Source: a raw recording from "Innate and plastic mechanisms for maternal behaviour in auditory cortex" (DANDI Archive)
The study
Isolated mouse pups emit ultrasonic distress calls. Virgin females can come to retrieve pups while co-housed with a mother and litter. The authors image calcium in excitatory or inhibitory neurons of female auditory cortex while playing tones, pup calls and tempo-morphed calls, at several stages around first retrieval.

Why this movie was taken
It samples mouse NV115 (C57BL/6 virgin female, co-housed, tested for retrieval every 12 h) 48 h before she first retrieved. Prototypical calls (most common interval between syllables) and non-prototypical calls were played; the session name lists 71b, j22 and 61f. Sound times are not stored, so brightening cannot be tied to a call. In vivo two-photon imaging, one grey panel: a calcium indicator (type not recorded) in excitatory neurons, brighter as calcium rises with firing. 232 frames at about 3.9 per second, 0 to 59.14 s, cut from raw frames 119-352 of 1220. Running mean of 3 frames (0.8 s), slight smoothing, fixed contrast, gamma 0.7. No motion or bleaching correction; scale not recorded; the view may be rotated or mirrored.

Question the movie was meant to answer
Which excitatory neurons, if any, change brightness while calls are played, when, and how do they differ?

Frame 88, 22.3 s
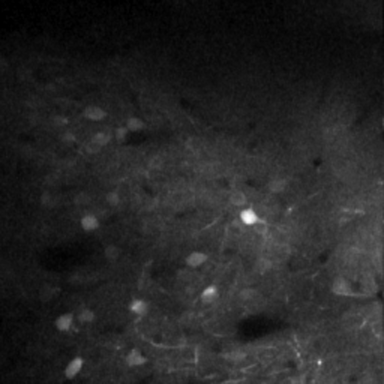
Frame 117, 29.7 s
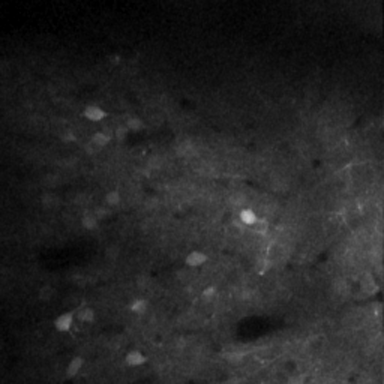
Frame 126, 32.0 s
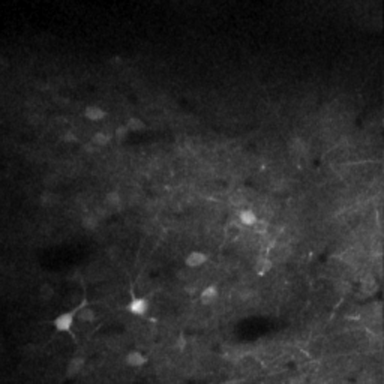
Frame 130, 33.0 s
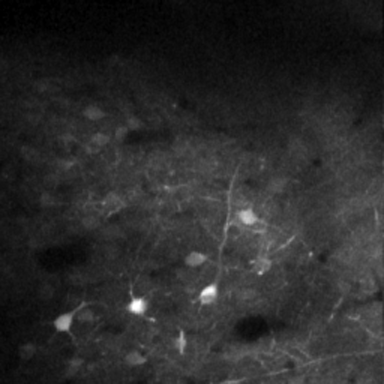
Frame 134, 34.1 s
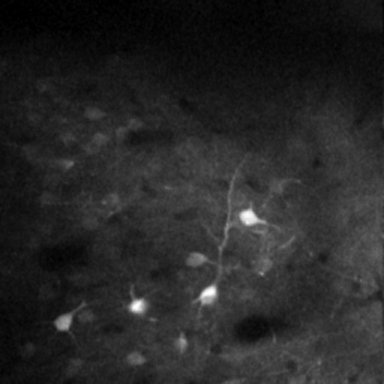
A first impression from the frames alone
Curved process and spindle-shaped profile on one path light separately, then together. Frames: from about 22 to 26 s a curved process runs from just below the compact neuron toward the place where the small spindle-shaped profile later appears, while that profile is dark. At 33 s the profile is bright and the process dark. At 39.4-42.5 s both are lit and look continuous along the same curve. Inference: either two cells touch or cross here, or one neuron has a branch that can be active apart from its thicker part. My notes treated these as unrelated events.

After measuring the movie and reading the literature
Thin process overlaps an independently active small profile
In one mouse's auditory cortex a thin curved nerve process and a small spindle-shaped profile usually light up separately and once lit together, most simply because two different neurons overlap at that spot, though no depth view exists to prove it.

First, what could not be tested: no depth stack exists, so touching, passing over and belonging to one cell cannot be separated directly. All counts come from one site in one mouse, in windows chosen after seeing the traces.

The observation is right. In the main movie the curved process is bright in frames 88-105 with the spindle dark, the spindle in frames 127-138 with the process dark, and both from frames 154-155 to about 164-166. Across three recordings the spindle top stays within 1 sd of quiet in 7 of 8 process peaks, and 2 of 3 spindle events lack a clear process event. The later recording shows each alone by eye, although its spindle event is only 2.4 sd in the automatic measure.

Could processing have made this? A two-photon plane has thickness, so structures at slightly different depths merge into one apparent path; that is the favoured explanation of the continuity. The three-frame mean can blur onsets by about a frame, so order in the joint event cannot be read. It cannot make separate events seconds apart. The minute-long excerpt limits the sample. Motion and saturation are ruled out at these frames.

I favour two neurons overlapping, at about 82%. The process reaches the same height with the spindle dark or lit (96 and 100 versus 90). In the main movie distant patches brighten with the process and stay flat in the spindle's solo event, as one neurite weaving through the plane would (inference; grouping by correlation is standard, PMC12121936). The process is not likely to be a branch of the compact neuron, whose activity is unrelated.

Several measurements weaken this. The ridge crosses the spindle's axis but fades near its far edge: 7.0 and 5.2 sd at x=187-191, only 1.5 sd beyond, and weak in the other movies. I had first claimed that it ran past. The bead that follows the process is only 1-2 sd in the later recording. A diffuse glow lies by the spindle once as the process fades. The process sometimes lights with a neighbouring vertical line and may join it.

One neuron with a separately active branch gets about 11%: branch-specific events in layer 5 tufts were about 3% and the smallest (PMC6974354), whereas separate events are the majority here. The shared onset is ordinary: chance 0.09, and 14 of 178 other sites began within two frames of it.

The nearest opened paper, PMC8815790, already describes dendrites adding false transients to a cell's region. What is new is only this example. The source paper was not readable.

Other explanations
1. One neuron whose branch is active apart from its thicker part: about 11%. For: visual continuity in the joint event, the ridge fading near the spindle's far edge, near-simultaneous onset. Against: independence in both directions, equal process height either way, distant patches following the process only. In layer 5 tufts about 3% of transients were branch-specific, limited to the smallest (PMC6974354); here they are the majority.
2. Two neurons in real contact with functional coupling: about 6%. For: the overlap persists across recordings. Against: mostly separate activity and an unremarkable joint onset. Not testable without depth.
3. Motion, focus or display artefact: about 1%. Small shifts, no saturation, recurrence.
4. Process belongs to the compact neuron: unlikely; that cell was falling to its baseline (25 to about 0) when the process was bright and reached 413 at f132 with the process flat.
5. The process joins the neighbouring vertical line at x about 197-201: possible. They light together and look close or joined in main f88-90 and 716 f87-89, but the line is dark in main f99-103. It would still be a structure separate from the spindle.

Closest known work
Nearest: PMC8815790 (opened in passages). Its Figure 1 legend describes a dendrite causing a false transient in a neuron's region, with a spatial profile not matching the cell. Same: a process and a cell profile sharing pixels with separate timing. Differs: unmixing method, other recordings. Left as new: only this particular site.
PMC12121936 (opened in passages): separate patches of one axon or dendrite grouped by correlated activity. Same logic as the patches here; differs: CA1 axons, with grouping checked against ground truth.
PMC6974354 (opened in passages): branch-specific events in layer 5 tufts are rare and small. Differs: identified single neurons.
PMC10515957 and PMC5661356 (not opened, abstracts only): demixing overlapping sources.

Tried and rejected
My first version said the ridge runs past the spindle. The wider test supports crossing to about the far edge only, so I narrowed it. The call-20 detector found no above-threshold event past the spindle in any movie, no process events in 707 and no spindle event in 716; noise estimates there include active frames, so a check used quiet frames. The call-16 'spindle_top' row used a background ring along the spindle and cancelled its signal, and 'upper137' was misplaced; both ignored. The call-6 'ext' box follows background. Factorisation split the spindle into a line and a rounder body, possibly another overlap or thin and thick parts of one cell; not pursued. No sound times, so no link to calls tested. Axon or dendrite not settled.

